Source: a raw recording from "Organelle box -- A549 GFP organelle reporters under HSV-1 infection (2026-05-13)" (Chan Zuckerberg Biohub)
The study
Live A549 human lung adenocarcinoma cells, each well carrying one GFP-tagged organelle marker, were left uninfected or infected with mCherry-tagged herpes simplex virus 1 at MOI 3 and imaged by spinning-disk confocal every 3 h.

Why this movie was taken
It is one of 8 uninfected control fields (well D2) for the MAP4 marker, to be compared with 16 infected fields (well C2). It was not chosen for what it shows and may be uneventful. Four panels show the same field: top left, GFP-MAP4 (microtubules), a maximum projection that may not span the cells' whole depth; top right, label-free phase reconstructed from brightfield, one plane; bottom left, the viral mCherry channel, which reports infected cells, one plane; bottom right, Hoechst (DNA), one plane. There are 8 frames, at 0, 3, 6, 9, 12, 15, 18 and 21 h after virus was added to the infected wells; no virus was added here. Scale 0.352 µm per pixel. Contrast is fixed, with gamma 0.7 on fluorescence; the brightest parts can saturate. Bleaching, drift and focus are uncorrected. Cells can move, divide or detach unseen between frames. Fields of one well may overlap and are not independent replicates.

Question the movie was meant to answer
Without virus, how do the microtubule marker, cell shape, cell number and nuclei look over 21 h, and does any of it change?

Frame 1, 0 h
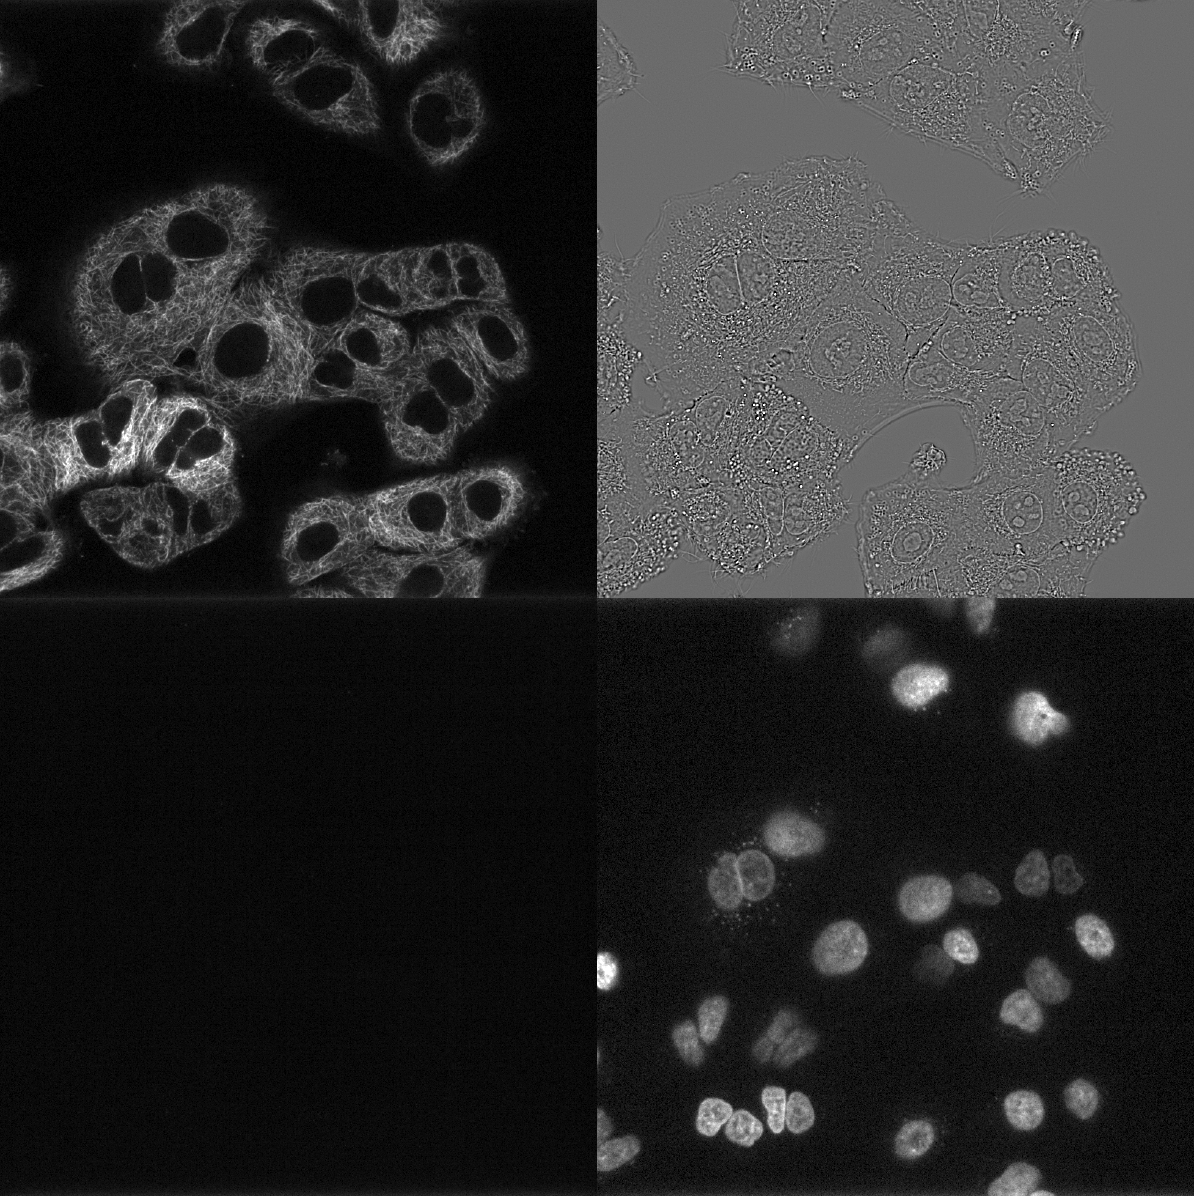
These A549 cells, a lung epithelial cancer line, grow as adherent islands, each cell supported by a microtubule network that carries organelles, helps set cell shape and is rebuilt into a spindle at division. GFP-MAP4 binds along microtubule walls and, in other work, stabilises them. Incoming herpesvirus capsids are known to be carried by dynein along microtubules to the nucleus [PMC2900298], and infection can later reorganise the array; these virus-free cells show what the network does by itself.

At 0 h the cells appear to be in interphase. MAP4 marks dense filament meshes around dark nuclei, and I see no spindle or condensed chromosomes. Phase shows thin cell margins extending beyond the MAP4 mesh, so the imaged slab probably sits above the flattest parts of the cells. The cells are spread and joined, with a smooth concave edge spanning one gap, probably under tension, while phase shows nucleoli and many cytoplasmic granules. MAP4 is brighter in one cluster, which could reflect reporter expression or cell thickness.

The population is uneven: one large cell appears binucleate, with a MAP4-positive line between its closely pressed nuclei, and another nucleus is lobed, both plausible in an aneuploid line. Hoechst dots around the paired nuclei may be mitochondrial DNA or dye in lysosomes. A small rounded body in the gap may be a dying cell or fragment. The viral channel is blank, as expected.

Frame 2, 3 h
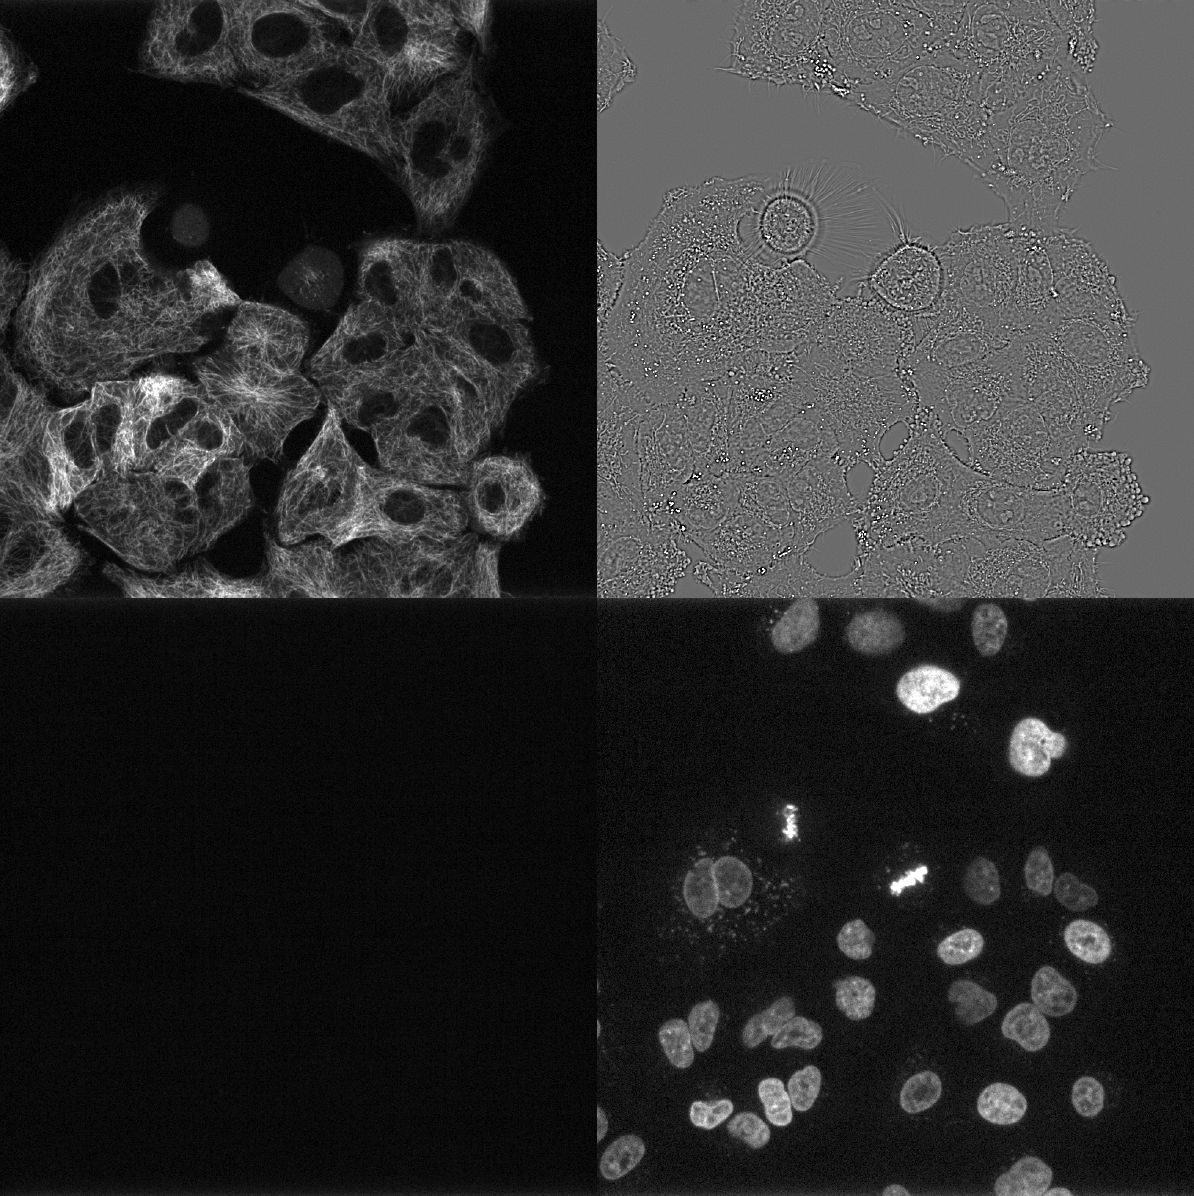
The cells are cycling. Where one large nucleus lay at 0 h, two smaller ones now sit in adjacent, flattened cells, each with microtubules radiating from a focus, so that cell most likely divided unseen and its daughters are rebuilding their interphase arrays. Two neighbours have rounded up, with their chromosomes aligned in edge-on plates typical of metaphase. Phase shows fine retraction fibres anchoring at least one of them.

MAP4 differs between the two in a way that cell height largely explains. In the rounder cell it is diffuse and fills a disc only about 13 µm across inside an 18 µm phase outline, so the imaged slab probably cuts a narrower level of the sphere and may miss the spindle. In the broader cell it fills most of the outline and shows spindle-like streaks near the plate. Cdk1 phosphorylation is also known to lower MAP4's microtubule affinity in mitosis [PMC7479186], which could enlarge the diffuse pool.

Cells have also spread into the lower gap, leaving small openings, and an extension joins the upper island to the central one. MAP4 filaments now cross nuclei and fill thin margins, but much of that is probably a lower focal plane than at 0 h.

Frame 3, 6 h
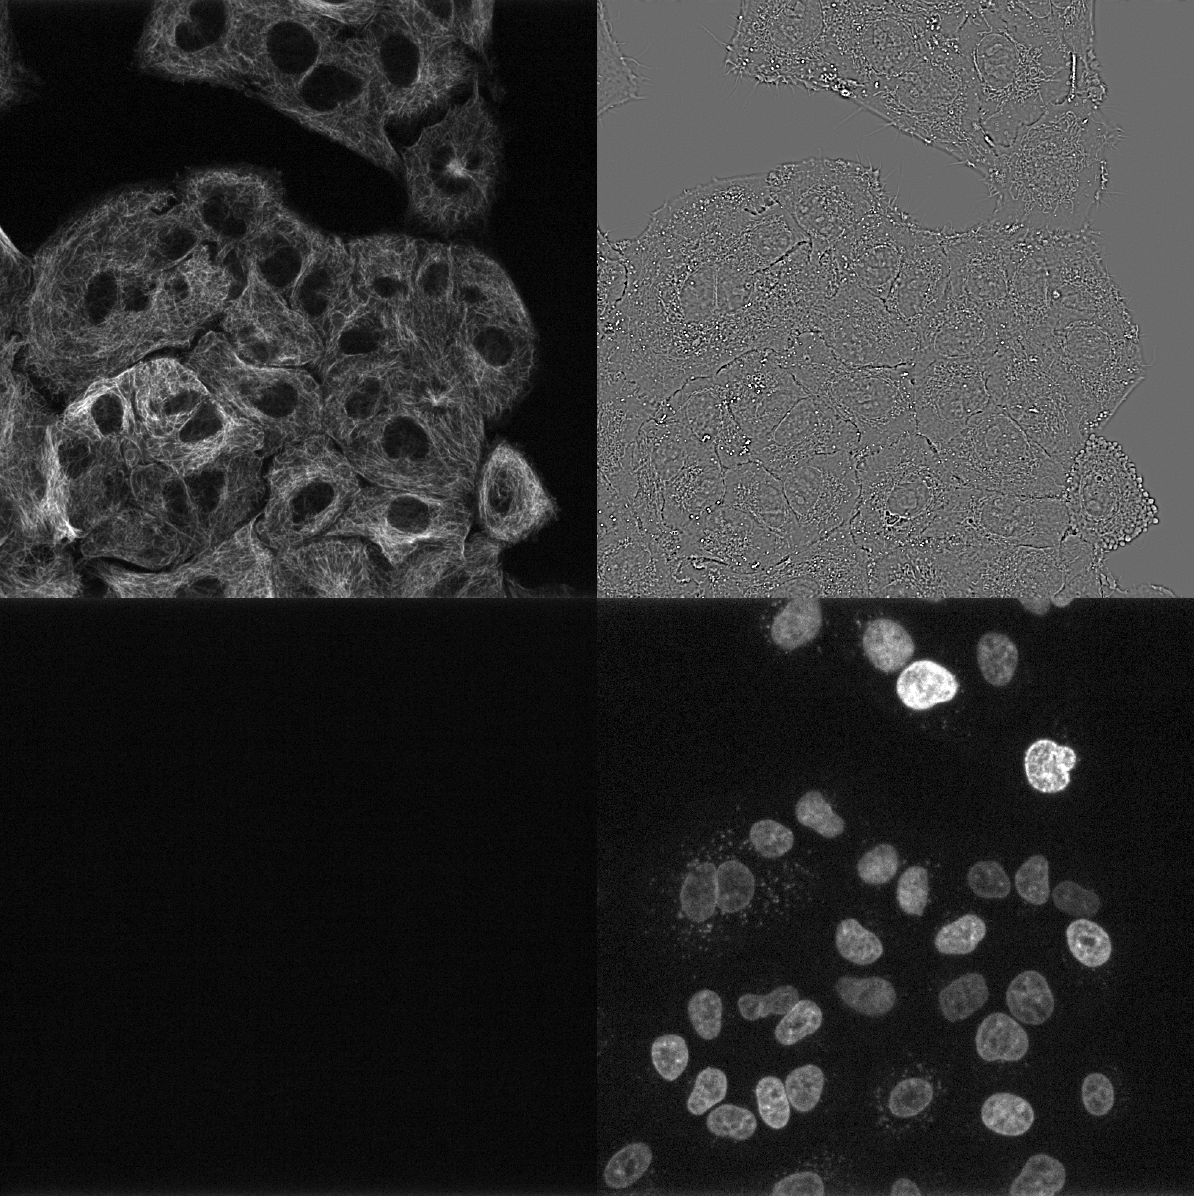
Both metaphase cells have completed division since 3 h: two pairs of smaller, decondensed nuclei replace their plates, and the four daughters have spread into the upper gap to join the binucleate cell's island to its neighbours. MAP4 is filamentous again in all four. Loss of Cdk1 activity after anaphase would be expected to restore MAP4's microtubule binding, but flattening back into the imaged depth would have the same effect. The daughters from the earlier division have lost their radial foci and now carry ordinary meshes around dark nuclei.

The lobed-nucleus cell is probably entering mitosis. Its chromatin is coarsely clumped, and its microtubules converge on a bright focus beside the nucleus, as expected when centrosomes mature in prophase. MAP4 also shows it drawn back from its upper neighbour. A smaller MAP4 focus lies over a large nucleus in the central island, near its right edge, and may mark another cell approaching division.

The binucleate cell remains undivided, arguing against a pair caught just after division. Spreading cells have closed most of the lower openings.

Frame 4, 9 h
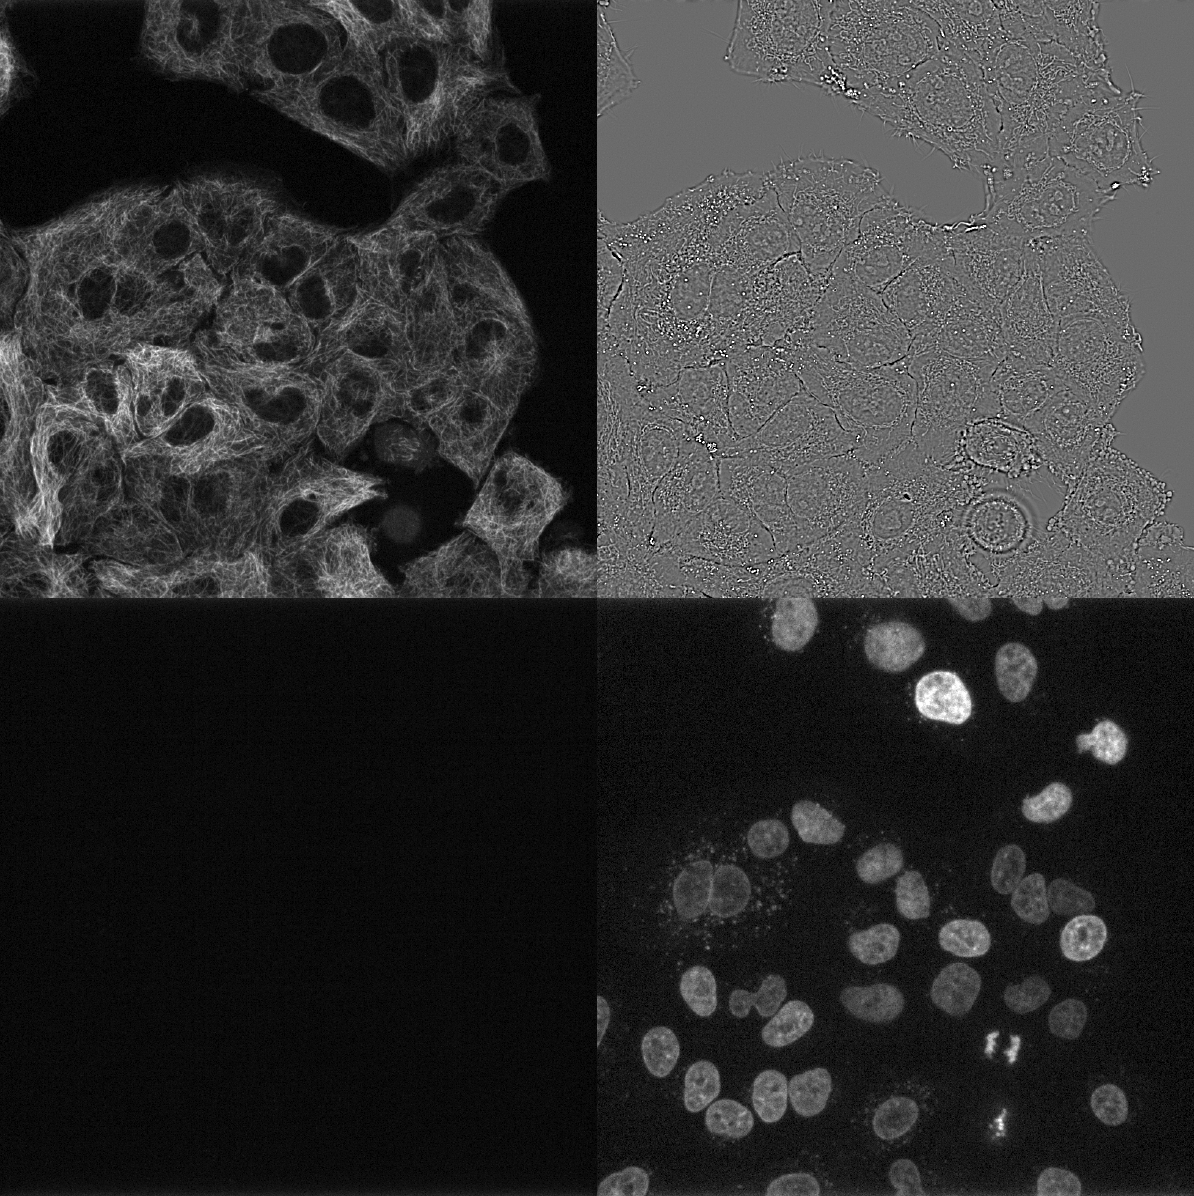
Division continues at several stages in these virus-free cells. The lobed-nucleus cell has divided, as its prophase signs predicted, and its two daughters now bridge the upper and central islands; one nucleus carries a bud, so the irregular shape returned after mitosis. Near the right margin, two smaller, dimmer nuclei replace the large one that had a MAP4 focus over it at 6 h, so that cell probably divided too.

Two neighbours have rounded up. One is in anaphase, its sister chromatid sets about 8.5 µm apart between centres, with MAP4 on curved fibres between and around them; the other has a ragged chromosome bar, probably an edge-on metaphase plate, and only diffuse MAP4. Rebinding as Cdk1 activity falls would fit that contrast. However, the metaphase cell's MAP4 disc is only about 13 µm across inside an 18 µm phase outline, so its spindle may simply lie outside the imaged slab.

A cell at the right edge, whose margin was studded with round beads from 0 to 6 h, has spread and its beads have shrunk, making them more likely reversible blebs than death. The binucleate cell remains undivided.

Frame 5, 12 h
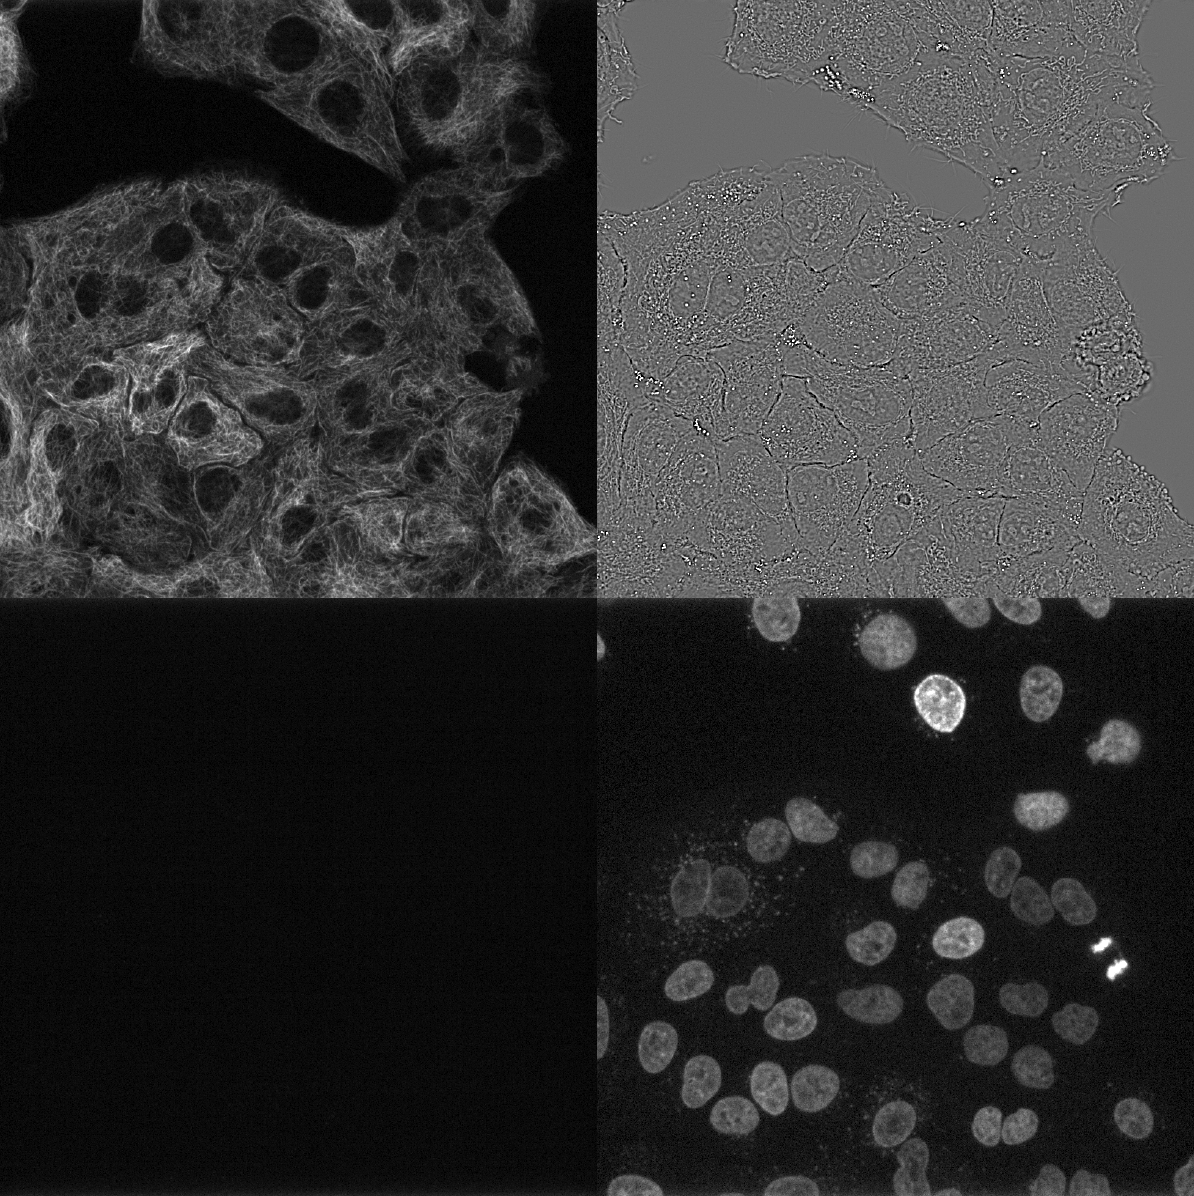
Both cells that were mitotic at 9 h have completed division. Where each stood there are now two decondensed nuclei, and the daughters have flattened with filamentous MAP4 meshes, filling the gap around them. The pair from the metaphase cell has smaller nuclei lying closer together, as expected if it exited later and its nuclei are still expanding.

A cell at the island's right edge, whose nucleus was bright with a MAP4 focus beside it at 9 h, is now in anaphase, its compact chromatid sets about 10 µm apart between centres. Phase shows it pinching into two blebbed lobes, so cytokinesis is probably under way; the 9 h anaphase cell was blebbed too, whereas the metaphase cell was smooth. In other cells, anaphase blebs are known to relieve cortical pressure while the equator contracts. MAP4 marks a short tuft of fibres beside each chromatid set in an otherwise dim cell, so microtubules there do carry the marker, although cell height limits how much of the spindle is seen.

The budded nucleus keeps its shape, and the binucleate cell remains undivided.

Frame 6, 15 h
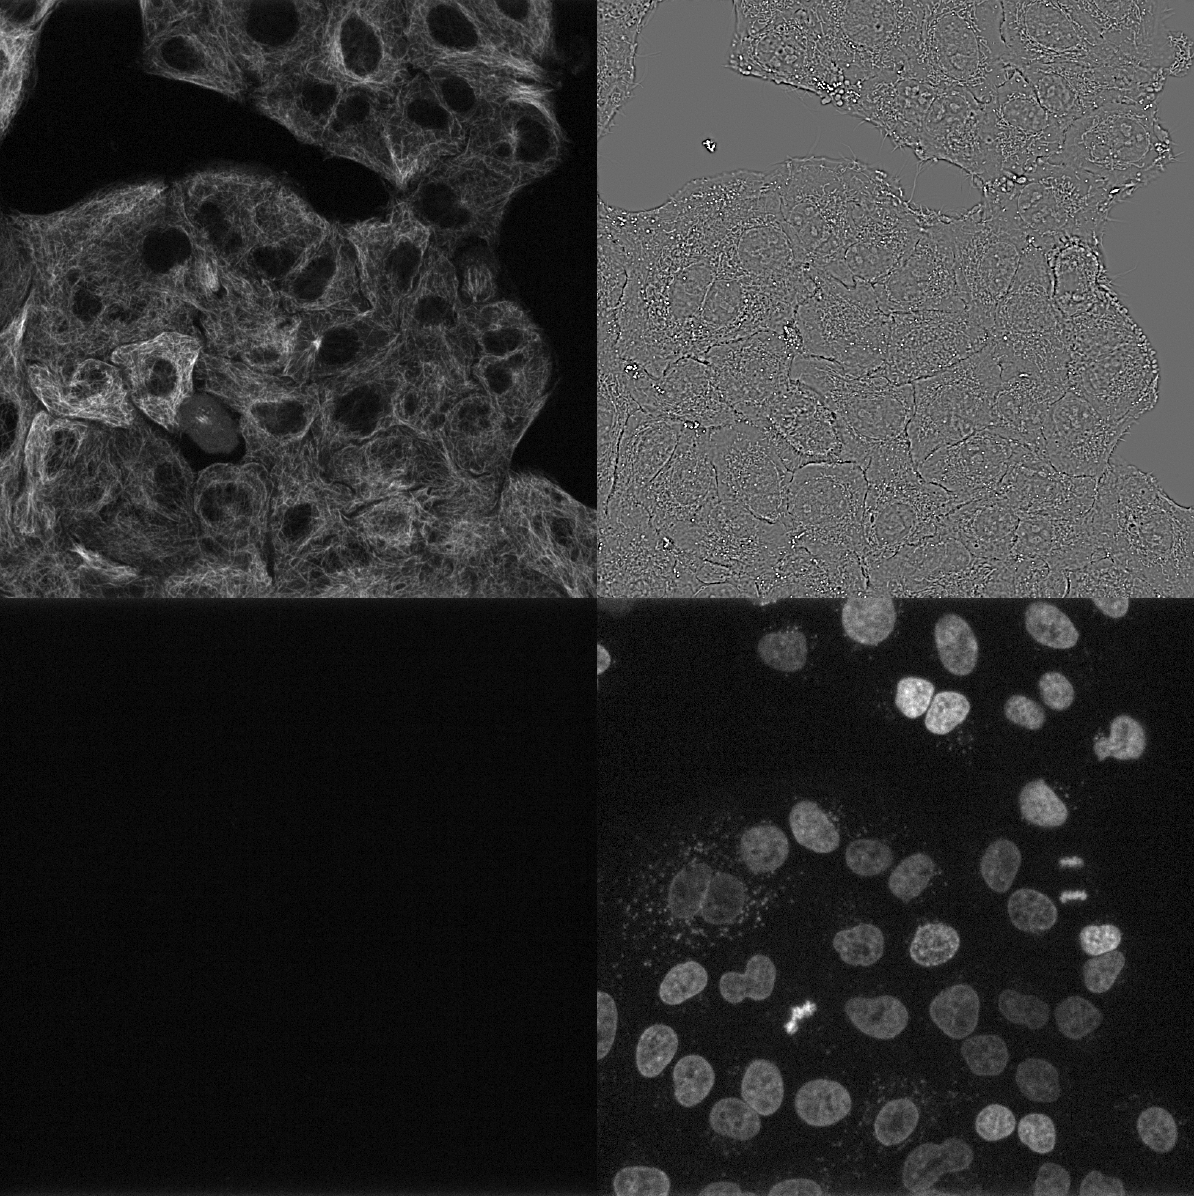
These virus-free cells keep dividing. The 12 h anaphase cell now has two decondensed nuclei and flattened daughters with filamentous MAP4. In the upper island, the large bright nucleus and a neighbour have each been replaced by two smaller nuclei, so both probably divided unseen.

A MAP4-bright cell that carried filaments at 12 h has rounded up around a ragged chromosome bar, probably late prometaphase or metaphase. Its MAP4 is mostly diffuse, with a small cluster of spindle-like streaks near the chromosomes. The interphase mesh has gone, as expected when it is dismantled for the spindle. The large diffuse pool fits the reduced microtubule affinity of mitotic MAP4 seen in other work [PMC7479186], but a thin slab that includes much cytoplasm and little spindle would look similar, so this cell alone cannot show unbinding.

At the right edge, another cell is in anaphase, its chromatid sets about 12 µm apart. MAP4 marks a barrel of parallel fibres between them, probably the central spindle. The separation is larger than in the 9 and 12 h anaphase cells, so this cell is probably further along.

A central cell with speckled chromatin and a MAP4 focus beside its nucleus may enter mitosis next. The binucleate cell remains undivided.

